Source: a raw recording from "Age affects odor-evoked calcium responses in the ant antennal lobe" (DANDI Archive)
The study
The authors image odour responses in the antennal lobe of living clonal raider ants about two weeks old (nurse-like) or two months old (forager-like), given general odorants, alarm pheromones or paraffin oil solvent, and ask whether odour coding differs with age.

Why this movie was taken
It is one of many recordings across ants, ages and odours, not chosen for what it shows. A 16-day-old worker gets 48% propionic acid (general odorant), triggered from 2.4 to 7.4 s. GCaMP6s in Orco-positive olfactory sensory axons reports calcium in the glomeruli (two-photon, right lobe; up lateral, right anterior, though the picture may be rotated or mirrored). Top row: mean of 4 planes 25-70 µm deep; bottom: mean of 4 planes 85-130 µm deep; glomeruli elsewhere are missed. Left: fluorescence, contrast set separately per row. Right: dF/F against the first 3 volumes, dark grey no change, brighter a rise, black a fall. 40 volumes, 1.21 s apart, 0-47.18 s; pixel 0.385 µm. Planes are aligned in x and y only: depth shifts can give flicker or lobe-wide bright and dark mottling, and bleaching slow dimming; neither is corrected.

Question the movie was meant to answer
Does calcium in the glomeruli change around the odour, where, when and for how long, and can this be told from motion or bleaching?

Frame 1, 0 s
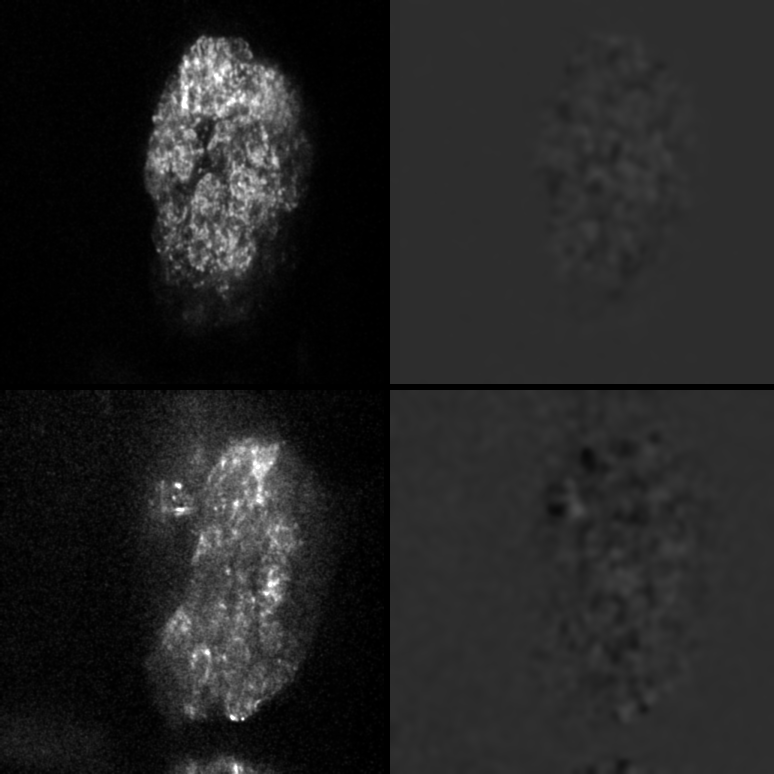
The antennal lobe is the ant's first odour-processing centre. In ants generally, sensory neurons in the antenna that express the same odorant receptor send axons to a shared glomerulus, where they drive projection neurons and local interneurons. An odour is thus encoded by which glomeruli activate, how strongly and for how long. Here GCaMP6s reports calcium only in the Orco-positive axons, so the signal is the lobe's sensory input, not its output. The experiment asks which of these axons propionic acid recruits. In flies, acids are detected largely by ionotropic receptors that do not need Orco, so the response here might be sparse.

The lobe is now at rest, 2.4 s before the trigger. In the shallow planes, resting GCaMP6s fills tightly packed, grainy glomeruli, with dark clefts where labelled terminals are missing. In the deeper planes labelling is patchier, and a small group of bright spots lies apart from the main lobe, possibly an axon bundle or an outlying glomerulus. dF/F is almost flat, with fine mottling and no glomerulus-shaped rise. The adjacent dark and bright spots at that outlying group suggest a slight shift of tissue rather than calcium. Because this volume is part of the baseline, flatness is partly built in.

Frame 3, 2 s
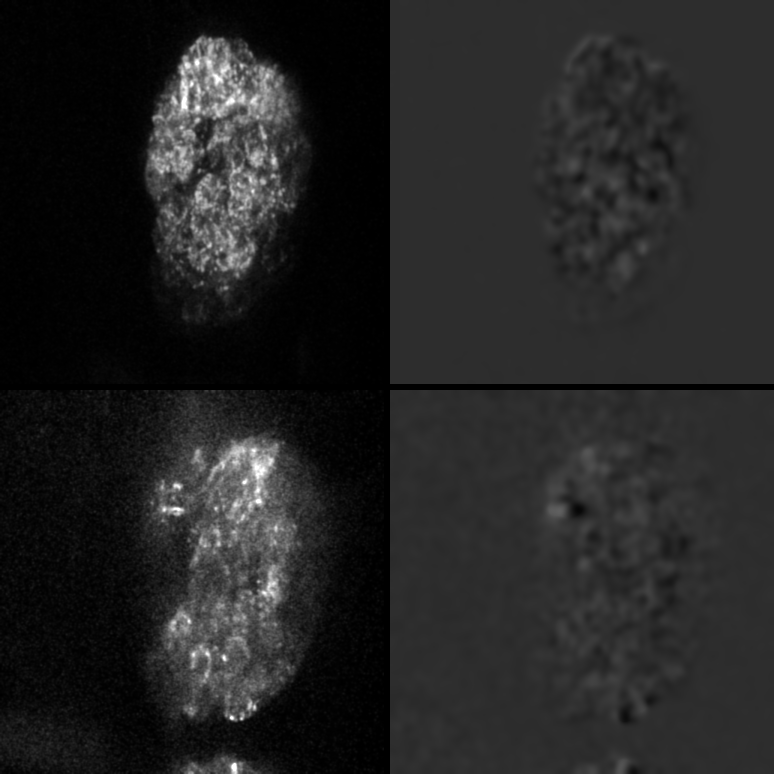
The Orco-positive axons still show no recognisable odour response. This volume falls at the trigger, and odour probably needs a little longer to reach the antenna, bind receptors and raise terminal calcium enough for GCaMP6s to report it. Resting fluorescence keeps the same glomerular layout, and most of the dF/F in both depth ranges is fine, mixed mottling.

What changed is mostly the tissue's position. At the outlying group beside the deep lobe, the bright and dark halves of the dF/F pair have swapped sides since 0 s, and its spots have shifted away from the main lobe. This strengthens the earlier motion reading, since calcium entry should brighten terminals in place. In the same volume a small labelled structure close to that group brightens by about a fifth, too early for odour and probably from the same shift. Some deep glomerular outlines also look different, and a faint brighter patch at the margin of the shallow lobe was dark one volume earlier; as all three volumes form the baseline, such opposite deviations are expected and do not indicate activation.

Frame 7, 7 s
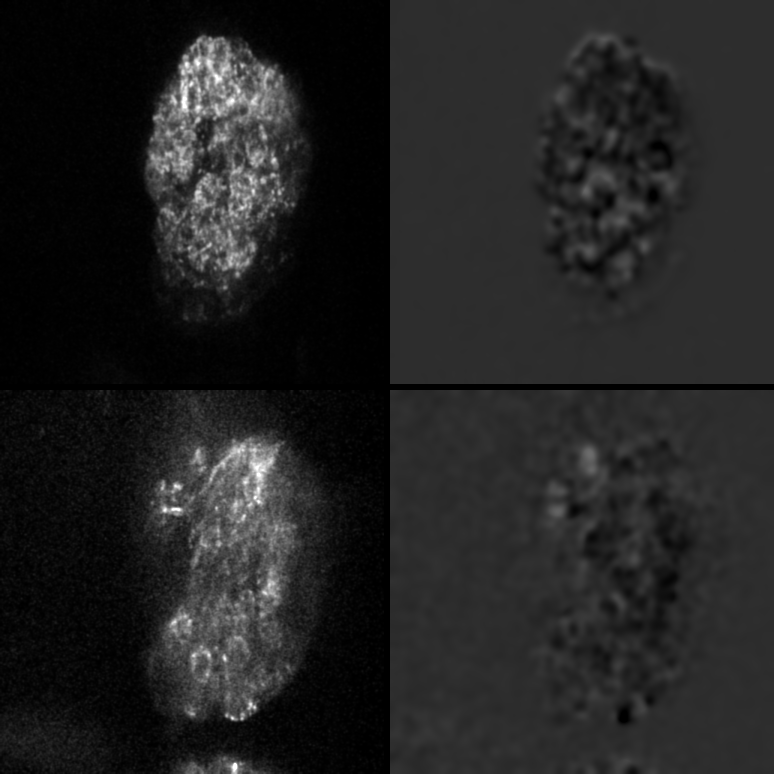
Five seconds into the odour trigger, the Orco-positive axons show no broad activation, and only one small site is a candidate response. Beside the deep lobe, close to the outlying group, a small labelled structure stays about 30 to 35% above baseline from 4 to 7 s. A sustained plateau could mean calcium entry into a few axons, but most of the rise had already come by 2 s, before odour could plausibly act. The adjacent outlying group keeps its bright-dark pair, so a displacement or depth shift that began before the odour explains both better.

Elsewhere, the mottling deepens gradually in both depth ranges, and lobe fluorescence slips about 3 to 4% below baseline, more at the deep side away from the outlying group. Slow drift in depth, perhaps with bleaching, explains this better than inhibition, because bright and dark grains intermingle without following whole glomeruli. The shallow marginal patch also persists, but it too predates the odour. In another recording from this ant, ethylpyrazine brightened glomeruli only about 5 to 7 s after the trigger, so propionic acid input may not yet have reached the lobe.

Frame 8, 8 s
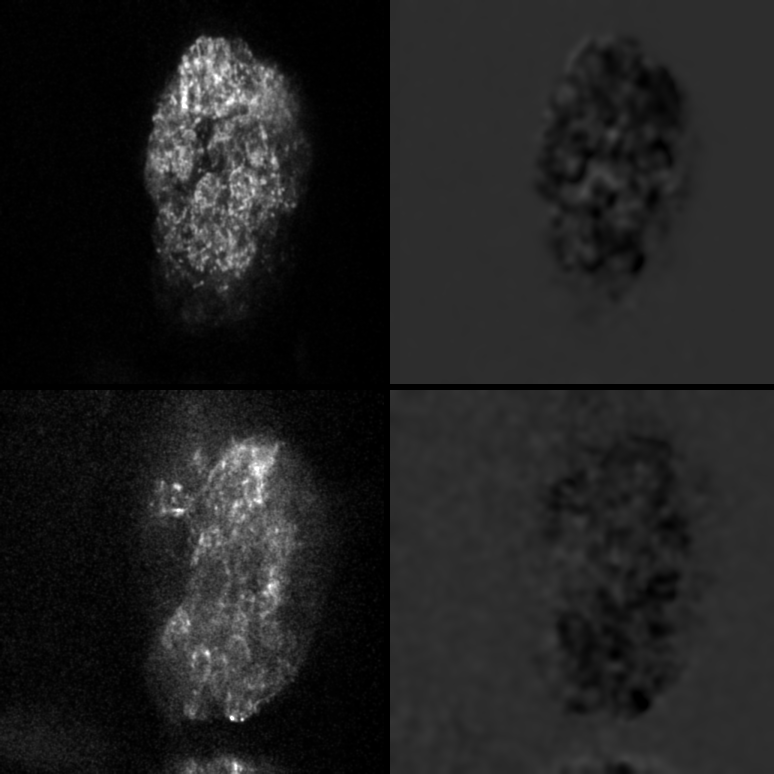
About one second after the odour trigger ended, the Orco-positive axons lose their only candidate response, and the manner of its loss points to moving tissue. The small site beside the deep lobe drops from about a third above baseline to baseline in one volume, and the bright half of the outlying group's dF/F pair vanishes with it. GCaMP6s in axons whose odour drive had stopped could dim within a second or so, but that would not explain why the outlying group's spots and the glomerular outlines slip back toward their pre-odour arrangement at the same moment.

The same volume brings something new: labelled terminals dim by about 6% in both depth ranges, most at one shallow flank, and the shallow marginal patch fades. Because the anatomy now matches the pre-odour lobe better than it did at 7 s, sideways displacement explains this loss poorly, and bleaching should not act in a single step. Terminal calcium may be starting to fall, although a depth movement that lowers the light collected could also do this.

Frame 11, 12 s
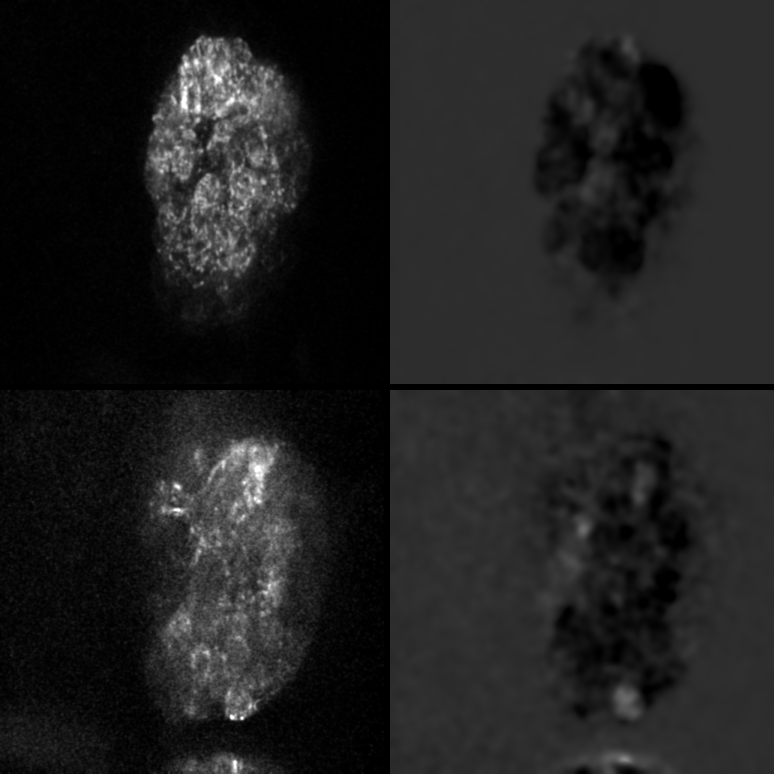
The Orco-positive axons now change in whole glomeruli, 2.5 to 5 s after the trigger ended. In the shallow planes, the grainy dF/F gives way to smooth, glomerulus-sized falls that deepen from 10 to 12 s. The strongest, at one flank, reaches about 70% of its resting fluorescence while its fine texture stays nearly unchanged. That favours a real fall in terminal calcium over displacement or bleaching, perhaps because receptor neurons fire less or local interneurons inhibit their terminals. In Camponotus ants, odours lower calcium in some glomeruli too, though there it was measured in projection neurons (PMC2841603).

In the deep planes, a rounded glomerulus at the end far from the outlying group brightens at 11 s and stays bright at 12 s, making it the best candidate for a delayed rise, and a weaker patch appears near the opposite end. This lag resembles the 5 to 7 s that ethylpyrazine responses took in another recording from this ant. A separate small spot, on the other side of the outlying group from the early candidate, brightens with a diffuse band along the lobe edge, and labelled tissue beyond the lobe gains a bright rim beside a dark interior. Movement is therefore still present, and a glomerulus entering the deep planes could mimic activation.

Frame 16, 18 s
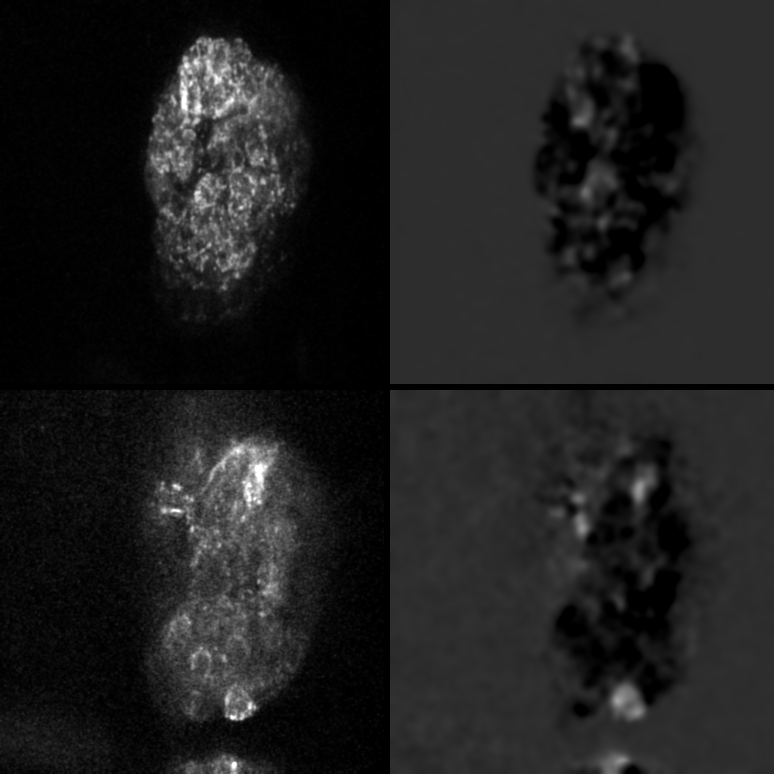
The Orco-positive axons keep diverging 5 to 11 s after the trigger ended, with falls and rises growing together over the same seconds. The shallow flank sinks to about 60% of its resting fluorescence and stays smooth and glomerulus-shaped, while many other shallow falls break into grains and one small spot beside the dark cleft begins to brighten. In the deep planes, the far-end glomerulus climbs to about 37% above its resting fluorescence, and the patch near the opposite end and the spot beside the outlying group also strengthen.

Both calcium and movement probably contribute. The far-end glomerulus gains its bright rim and rounded outline gradually, already visible by 13 to 15 s and crisp at 18 s; rising calcium in a dim glomerulus or slow entry into the imaged planes could each do this. Fine anatomy drifts away from the pre-odour pattern steadily at both depths, without a sudden step, which supports some slow depth movement. The dark flank is the better case for calcium, because its texture changes little while it dims. Lingering acid, prolonged receptor firing in a few axons and suppression in others would fit changes of opposite sign.

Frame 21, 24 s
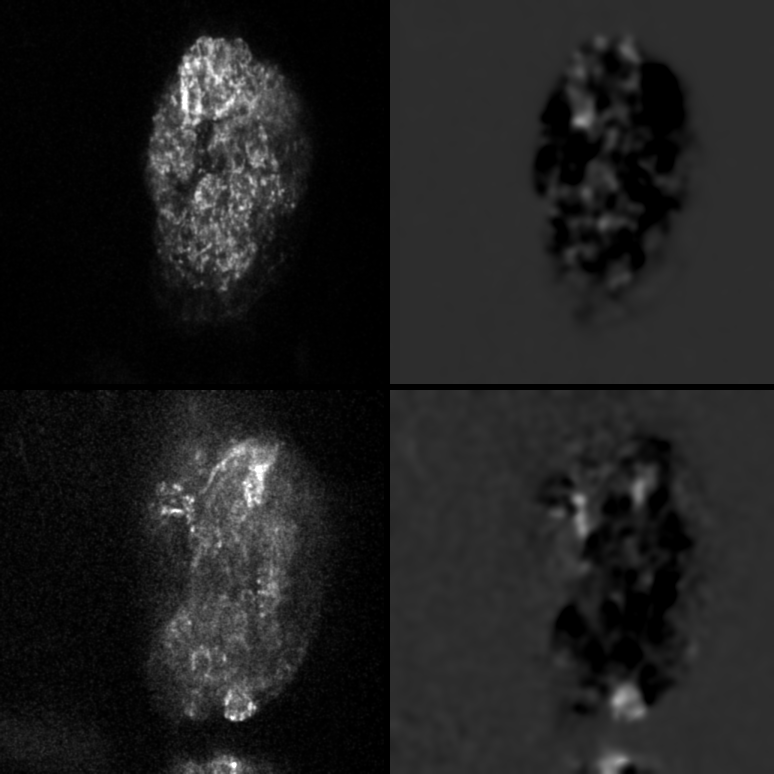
The Orco-positive axons reach a plateau 11 to 17 s after the trigger ended. The dark shallow flank bottoms out at about 55% of its resting fluorescence near 23 s, and the deep rises stop growing: the far-end glomerulus, the patch near the opposite end and the spot beside the outlying group peak by about 21 s and ease slightly by 24 s. The small bright spot beside the shallow cleft is the exception and keeps strengthening.

A fall and rises that level off together could be a slow response to lingering acid, with some terminals suppressed and a few still driven. Their persistence does not by itself argue for displaced tissue, because in another recording from this ant glomeruli excited by ethylpyrazine stayed bright for more than 20 s after the pulse. A stable depth offset could still produce the same plateau, and the fine anatomy has indeed stopped drifting as quickly. At 24 s the outlying group's spots change a little and the spot beside it lengthens along the lobe edge, a small local movement rather than a new response. No new glomerulus is convincingly recruited.

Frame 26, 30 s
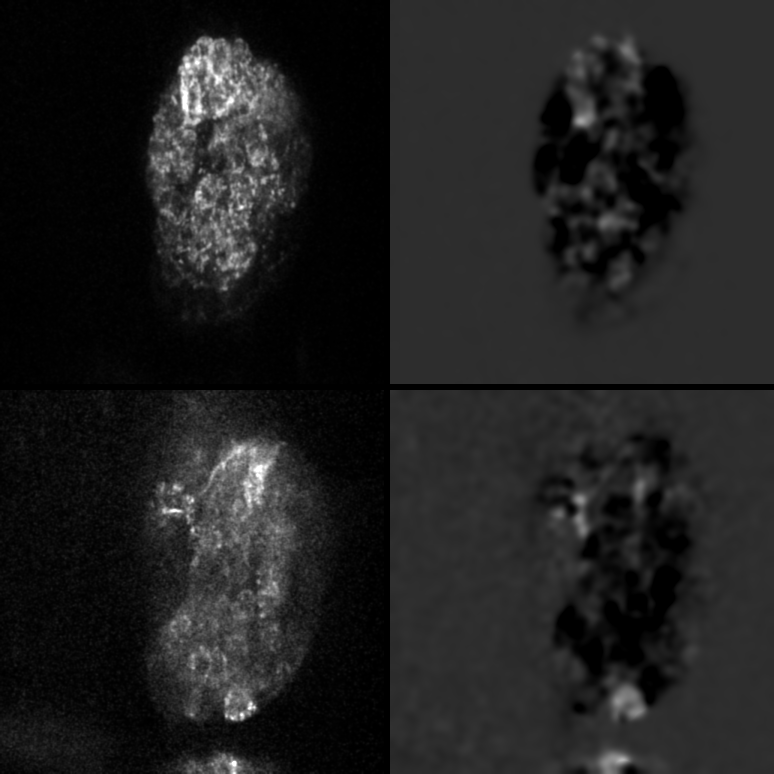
The shallow Orco-positive axons begin to recover 17 to 23 s after the trigger ended. Mean fluorescence of the shallow lobe climbs from about 83 to 87% of its resting level, and the dark flank regains brightness from about 57 to 64%, still too far below baseline for its dF/F to look lighter. The lobe's middle and its end nearest the flank recover too, while the side opposite the flank stays low. Bleaching cannot restore fluorescence, so terminals regaining resting calcium or tissue moving back in depth must contribute. Fine anatomy does not return to its pre-odour pattern, which cautions against simple return of the tissue, and recovery after suppression remains plausible.

The deep axons change less. The far-end glomerulus flickers but stays bright, the patch near the opposite end and the spot beside the outlying group fade slightly, and the dark areas keep their places. The small spot beside the shallow cleft still brightens, against the general recovery, so local deformation is probably acting as well. No new glomerulus is recruited.

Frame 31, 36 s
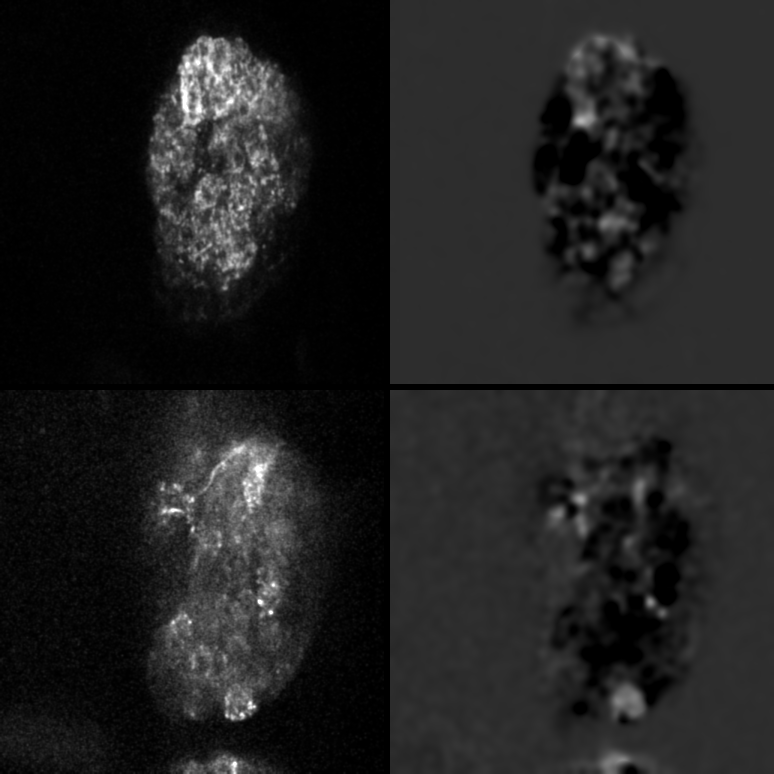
The shallow Orco-positive axons continue to recover 23 to 29 s after the trigger ended, while the deep ones shift locally. The dark shallow flank climbs from about 64 to 71% of its resting fluorescence and the shallow lobe as a whole to about 90%, although the opposite side stays dark. Terminal calcium may be returning as suppression wanes, or tissue may be moving slowly through the imaged planes.

In the deep planes little changes through 33 s; at 34 s a dark area on the outlying group's side, toward the far end, lightens and a thin bright arc appears at the lobe edge there. At 35 s a cluster of sharp puncta emerges in a single volume on the opposite flank, beside a persistently dark area, and it remains at 36 s. These puncta are much smaller than a glomerulus, so they could be a few axon swellings gaining calcium. Bright swellings already lay in this flank before the odour, which fits labelled terminals moving back into the planes better. The far-end glomerulus stays bright. Independent spontaneous activity in the puncta cannot be excluded.

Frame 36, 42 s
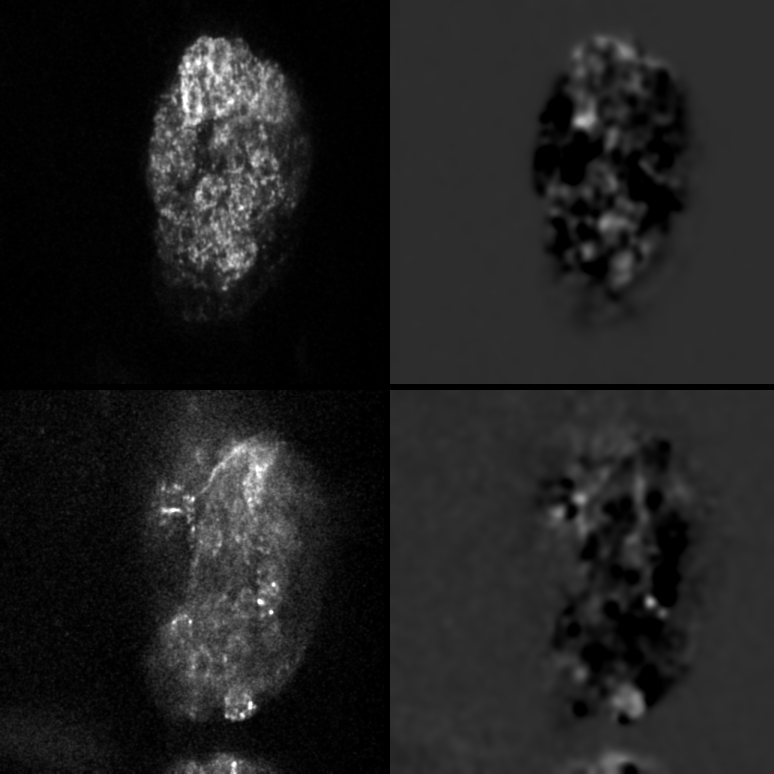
The shallow Orco-positive axons keep recovering 29 to 35 s after the trigger ended, and the deep ones rearrange gradually with no new glomerular response. The shallow flank rises from about 71 to 81% of its resting fluorescence, so the fall that followed the odour is slowly reversing there, while the opposite side and the tissue by the cleft remain dark. Returning calcium or slow depth movement could each produce this.

The sharp puncta beside the deep dark flank persist through every volume from 36 to 42 s. GCaMP6s reporting brief spontaneous bursts would be expected to flicker, so this steadiness favours labelled swellings that moved into the planes, although tonically elevated calcium is still possible. Around them the tissue keeps shifting slightly, most clearly from 40 s: the outlying group loses several spots and is left mainly with a short bar, and a thin rise follows the fibre-like lobe edge. The patch near the end opposite the far-end glomerulus, the strongest of the earlier deep rises along with the spot beside the outlying group, has faded to about half its peak. The far-end glomerulus itself stays bright, so the deep sites do not decay together.

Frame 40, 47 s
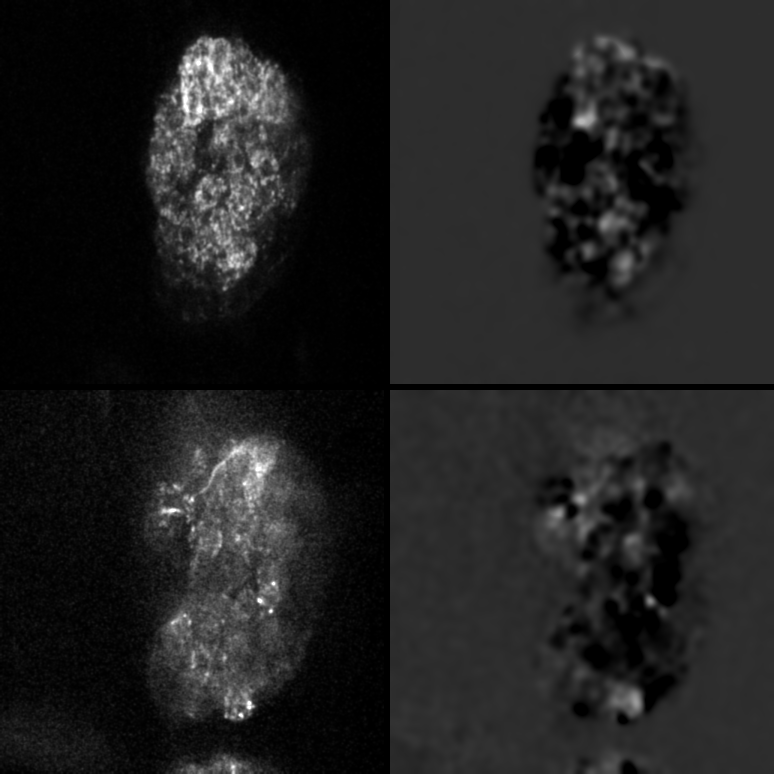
The Orco-positive axons end the recording, 40 s after the trigger ended, partly recovered in the shallow planes and still displaced in the deep ones. The shallow flank that fell most after the odour is back to about 88% of its resting fluorescence, and its dF/F is now visibly lighter, while the side opposite stays near 79%. In the deep planes, a small rounded patch midway between the outlying group and the dark flank, already slightly above baseline at 42 s, strengthens from about 45 s. Spontaneous calcium entry into one glomerulus could produce this, but by 47 s the outlying group has regained spots around a now curved bar, with a diffuse rise beside it, and a dark cleft appears near the puncta. Labelled terminals moving through the planes explain these changes together. The puncta stay visible, though their dF/F rise weakens, and the far-end glomerulus remains bright.

Across the movie, no convincing rise appears during the pulse. A slow shallow fall and partial recovery, with delayed deep rises, followed it; these could be a weak response of mixed sign to propionic acid, but redrawn anatomy means movement contributes. Missed glomeruli or Orco-independent neurons may also have detected the acid.

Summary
Orco-positive sensory axons converge on glomeruli, where, in ants generally, they drive projection neurons and local interneurons. GCaMP6s here reports calcium in this sensory input only. From 0 to 2.4 s the axons showed mottling and small shifts. During the odour (2.4 to 7.4 s) no glomerulus was clearly recruited. One small deep site stayed bright from 4 to 7 s, but most of its rise had come by 2 s, and it was lost at 8 s as the anatomy slipped back toward its pre-odour arrangement.

From 8 s the terminals dimmed, in whole shallow glomeruli by 10 to 12 s. One shallow flank fell to about 55% of rest near 23 s and recovered to about 88% by 47 s; its opposite side stayed low. In the deep planes, a far-end glomerulus, a patch near the opposite end and a spot beside the outlying group brightened from 10 to 12 s and peaked by about 21 s. The patch and the spot then faded to about half; the far-end glomerulus stayed bright. Fine anatomy drifted throughout, and sharp puncta appeared at 35 s.

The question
The movie answers partly. No convincing rise occurs during the pulse; the early candidate is best explained by movement. The slow changes after 8 s are harder to dismiss. Bleaching cannot cause a fall that recovers, and the flank kept its fine texture as it dimmed. In a second propionic acid recording from this ant, the same flank fell and recovered, and the same three deep sites brightened, with similar timing. Shallow falls with later recovery also followed propionic acid in two other ants, but not ethylpyrazine in this ant or alarm pheromone in an older one, where dimming mostly kept spreading. Ethylpyrazine also shows that responses here can begin 5 to 7 s after the trigger and outlast the pulse by more than 20 s. A delayed response, mainly of suppression, is therefore plausible, but repeatable odour-triggered movement would look similar, the anatomy is redrawn by 47 s, and no solvent trial was compared. Small or unimaged responses cannot be excluded.

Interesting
1. The shallow flank's fall and recovery (8 to 47 s) could be slow suppression of sensory terminals. In Camponotus, odours lower calcium in some glomeruli, more slowly than they raise it, but in projection neurons (PMC2841603). Confidence is low to moderate. Acid and solvent trials with a calcium-insensitive red reference in the same axons would separate calcium from depth shift.

2. Several deep glomeruli have brighter rims than cores, clearest in the far-end glomerulus at 18 s. Sensory terminals may occupy an outer layer, as in honeybee glomeruli, leaving the core to other neurites. The rim pattern is fairly clear; the interpretation is moderately likely. Co-labelling Orco axons, projection neurons and synapses at high resolution would test it.

3. A thin strand along the deep lobe edge runs toward the outlying group, sharpest at 36 and 47 s. It may be an axon bundle supplying that group, or merely a lobe margin passing nearby. Confidence is low to moderate. A dense depth stack, or tracing single sensory axons, would decide.

